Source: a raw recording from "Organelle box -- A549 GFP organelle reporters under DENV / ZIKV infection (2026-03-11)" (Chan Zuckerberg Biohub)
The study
Live A549 human lung adenocarcinoma cells, each well carrying one GFP-tagged organelle marker, were imaged in 3D every 6 h on a spinning-disk confocal: two uninfected wells, one dengue-infected, one Zika-infected. The collection allows each organelle marker to be compared across these conditions.

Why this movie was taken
It is one of 17 uninfected fields for the PNPLA2 marker (wells A3 and B3), to set beside 9 dengue and 9 Zika fields; nobody chose it for what it shows. Left: GFP-tagged PNPLA2, a marker for lipid droplets, as the archive's maximum projection, which may miss part of the cells' depth; reduced in size, gamma 0.7, brightest parts may saturate. Right: the same field in label-free phase, one plane, reconstructed from brightfield. 0.353 µm per pixel. Only 4 frames, at 0, 6, 12 and 18 h after the first; filming began a few hours after virus was added to the infected wells. Contrast is fixed across the set; bleaching, drift and focus are uncorrected. Cells can move, divide or detach unseen between frames. Fields of one well may overlap and are not independent replicates.

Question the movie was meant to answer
Without virus, how do the PNPLA2 signal and the cells' number, shape and position compare across the four time points, and how much do cells differ from one another?

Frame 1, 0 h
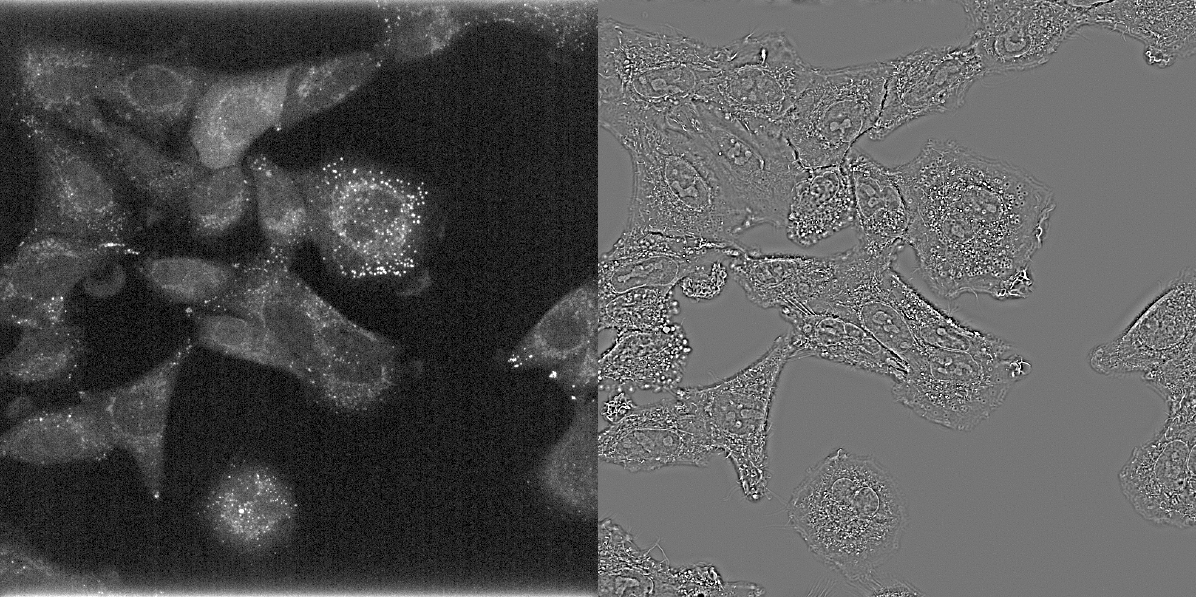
A549 cells store surplus fatty acids as triglyceride in lipid droplets, and PNPLA2 (ATGL) makes the first cut that releases them for membranes, signalling and mitochondrial oxidation. From other work, the lipase moves between cytosol, ER and droplet surface, with ABHD5 activating it and G0S2 restraining it; the GFP tag reports where it sits and how much there is, not its activity. Dengue and Zika viruses are known to exploit droplets and their lipids, so these uninfected cells show how much the marker varies without virus.

The cells form a subconfluent, spread epithelial-like sheet with open space around it and a few separate cells, and no clear mitotic figure. Their PNPLA2 differs strikingly. One broad cell at the sheet's edge carries dozens of bright puncta around its nucleus and out into its cytoplasm, probably lipase-coated droplets, and a solitary cell is also richly punctate. Most neighbours show a weak haze with fine specks, while one is bright but mostly diffuse, so total tagged protein and punctate protein do not rise together. A faint perinuclear rim in some cells suggests an ER pool. Several cells packed with phase granules have little punctate signal, so those granules cannot all be PNPLA2-coated droplets. A small vesicle-filled rounded body beside the sheet may be a dying cell or fragment.

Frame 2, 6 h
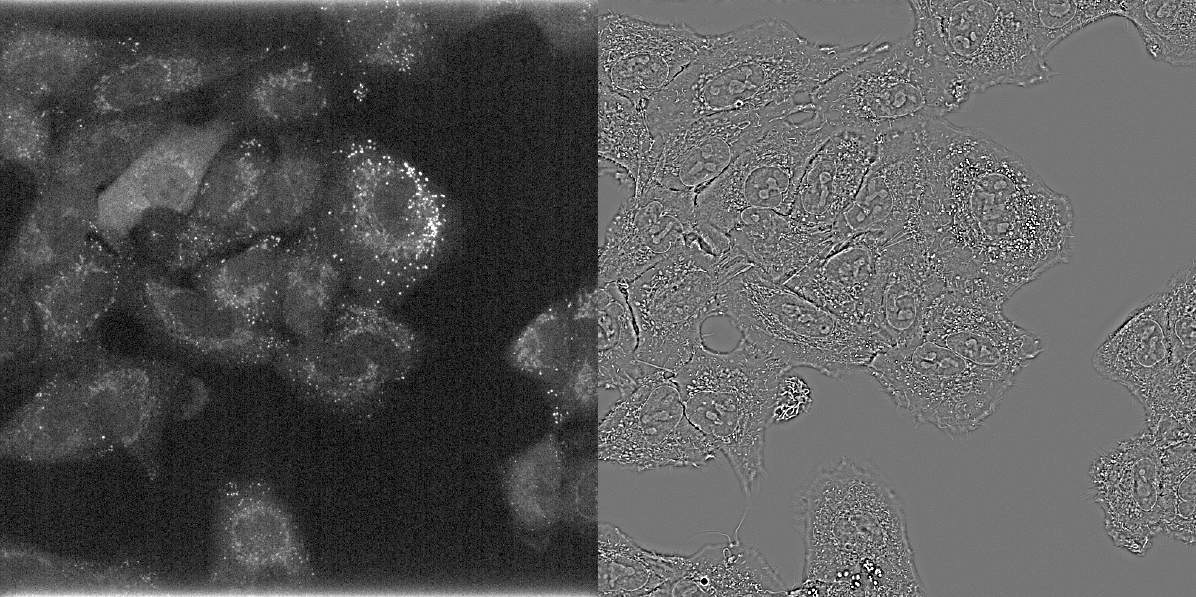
The sheet has closed ranks: over 6 h its cells spread and moved into the large internal gaps, leaving only small openings, and cells now cover roughly 63% of the field against 52% before. Both migration and unseen divisions could explain the extra crowding; no mitotic figure is visible.

Cell-to-cell PNPLA2 differences largely outlast this rearrangement. The broad edge cell, recognisable by place and shape, still holds by far the most bright puncta, over a hundred, now fewer over the nucleus and with the brightest crowded toward its free margin. These puncta coincide closely with refractile vesicles in phase, which strengthens their reading as lipase-coated droplets. Droplets may have been moved along microtubules or displaced as the cell spread, but turnover could give the same picture. What is probably the same bright, diffuse cell remains mostly diffuse, suggesting a stable expression difference rather than a brief state.

The solitary cell, if the same one, has elongated and lost most of its bright puncta, keeping a perinuclear haze. Its droplets may have been consumed, or lipase may have left them; flattening or focus could contribute. Large phase vesicles at its lower end lack matching PNPLA2 puncta, but they sit at the field margin, where their owner is uncertain and raised background could hide weak signal.

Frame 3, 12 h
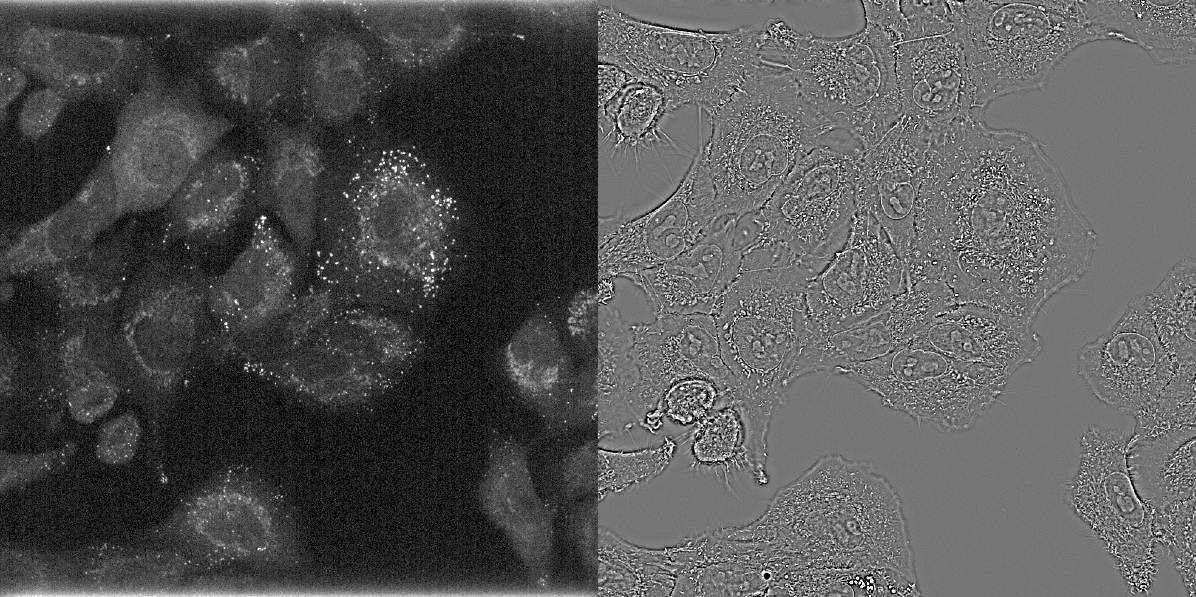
The cells redistribute rather than simply loosening: the interior opening filled by 6 h stays closed and total cell cover still rises slightly, yet a new gap of about 700 µm² has opened beside the bright, diffuse cell. The broad edge cell has meanwhile pushed its lamella several micrometres further into free space.

Two pairs of small, rounded cells, each about 14 by 17 µm, now sit beside or over the sheet, anchored by fine fibres. Their matched sizes and spiky attachments suggest daughters respreading after unseen divisions, although detaching or dying cells remain possible. They carry mostly diffuse PNPLA2 with few puncta.

The diffuse cell has broadened and dimmed, exposing a faint ER-like perinuclear pattern. It has lost about a quarter of its signal since 0 h, but the haze across all cells has fallen by a similar share, so bleaching or general flattening explains this better than a change particular to this cell. The edge cell remains the most punctate, so its droplet-like state has lasted 12 h, and its puncta already lie further from the nucleus on all sides. One interior cell now has brighter puncta gathered at its pointed end, perhaps from lipase recruitment or droplet growth. The formerly solitary cell has spread, meets neighbours and shows somewhat more puncta than at 6 h; the large phase vesicles now lie across a boundary from it, apparently in a neighbour.

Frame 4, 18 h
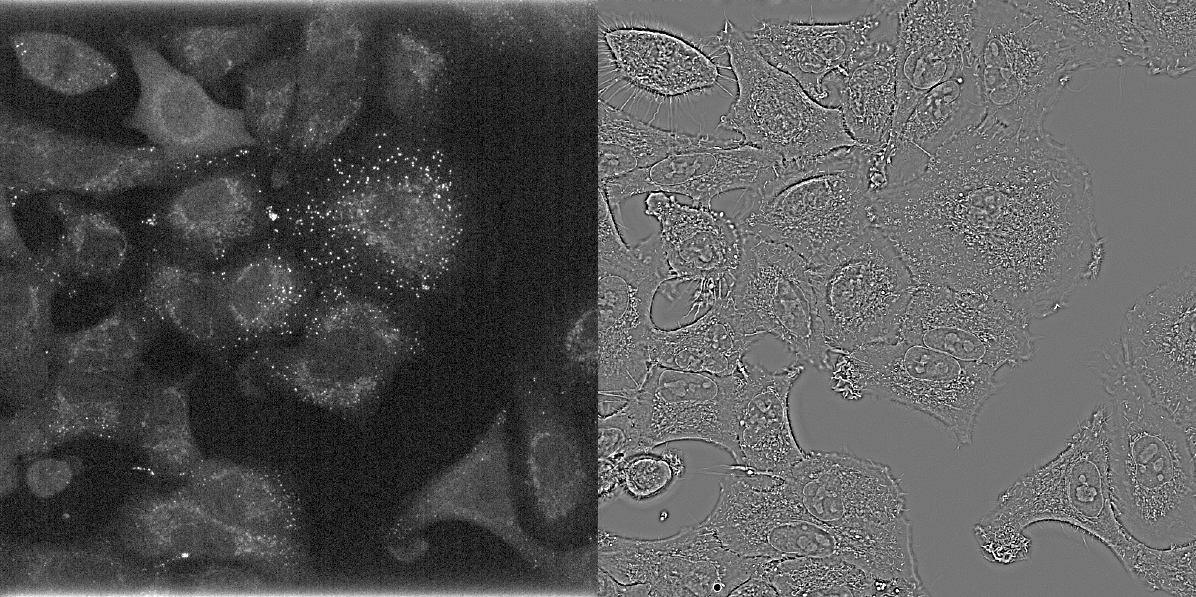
At least one cell now appears to be dividing. A large oval cell beside the sheet, held by radiating retraction fibres, shows no nuclear outline; instead a narrow band about 6 µm thick that excludes PNPLA2 crosses its short axis, as expected of a metaphase plate. Two cells with retraction fibres in other uninfected fields show the same band. The cell is larger than the rounded pair seen nearby at 12 h, so it is probably a different cell. Of the lower rounded pair, nothing remains in place: spread cells lie nearby, but a small rounded cell and another at the field margin could be the same pair displaced, so respreading is uncertain. Where the formerly solitary cell lay, two nuclei now each have their own perinuclear PNPLA2, through an unseen division or a neighbour moving in.

The sheet keeps reshuffling. The gap beside the diffuse cell has narrowed but not shut, smaller ones have opened, and a cell across the open space extends a long process ending in a ruffled or blebbing lobe.

The broad edge cell's many PNPLA2 puncta have dispersed further, especially toward its neighbours, and more can be counted, partly because they overlap less. Their crowding at 6 h was therefore reversible, probably through transport or changing cell shape, though droplet turnover would look similar. The interior cell, if the same, has lost its pointed end, with puncta along one side of its nucleus. The diffuse cell has narrowed yet stays diffuse, with a perinuclear rim. Across 18 h without virus, position and shape change more readily than these cells' distinct PNPLA2 patterns.

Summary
A549 cells buffer fatty acids by storing triglyceride in droplets and releasing it by lipolysis, which PNPLA2 begins. From other work, the lipase moves between cytosol, ER and droplet surface; its location here does not measure its activity. At 0 h a loose sheet held one broad edge cell and one solitary cell rich in puncta, one bright diffuse cell and mostly dim neighbours. By 6 h the sheet had closed its large internal gaps; the edge cell's brightest puncta crowded toward its free margin, and the probable solitary cell had lost most of its bright ones. By 12 h total cover had still risen, although a new gap had opened beside the diffuse cell, and two rounded pairs had appeared, possibly daughters. By 18 h that gap had narrowed, an oval cell with retraction fibres showed a probable metaphase plate, and the edge cell, spread further, had dispersed its puncta. Rounded cells still present at 18 h could be the earlier lower pair, so respreading is not established. The edge and diffuse cells kept their contrasting patterns while their shapes changed.

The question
The movie answers partly. All four frames show strong differences between uninfected cells: the edge cell stays most punctate, with roughly 120 to 180 bright puncta; the diffuse cell stays diffuse at about twice the typical haze; and most others carry a haze with sparse specks. The diffuse cell dims by about a quarter by 12 h, but so does the haze of the whole field, so bleaching or flattening is likely. The 0 h and 6 h frames suggest that a single cell's puncta can also fall sharply. Position and shape change at every interval. Cells cover about 52, 63, 67 and 72% of the field in turn, through spreading, movement and probably division; overlapping cells and movement across the field edge prevent a reliable count or growth rate. One field cannot define the uninfected range, nor can it show a viral effect.

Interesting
1. The punctate edge cell spreads markedly over 18 h and shows no division. It could be polyploid, senescent or slow-cycling, with lipid storage to match. Its puncta coincide with refractile phase vesicles, which supports droplets. Spreading is clear, the link to cell cycle is speculative. Test droplet load against DNA content, EdU uptake and senescence markers across many cells.

2. The diffuse cell holds ample PNPLA2 but few puncta, and bright diffuse cells also appear in other uninfected fields of both wells. It may lack droplets, or its lipase may not be recruited, for example through differences in droplet-coat proteins or ABHD5; tag overexpression is another possibility. Persistence is fairly sure, cause unknown. Test with a neutral-lipid dye, oleate loading and staining for these partners.

3. Some phase vesicles lack matching PNPLA2, most clearly in granular cells at 0 h. The large vesicles near the formerly solitary cell at 6 and 12 h are weaker evidence, because they lie at the field margin and probably belong to a neighbour. Such vesicles could be lysosomes, vacuoles, lamellar bodies (known in A549 cells, [PMC7846596]) or uncoated droplets. The mismatch is moderately sure, given a single phase plane. Test with neutral-lipid dye, LAMP1 and ABCA3 labelling in matched z-stacks.

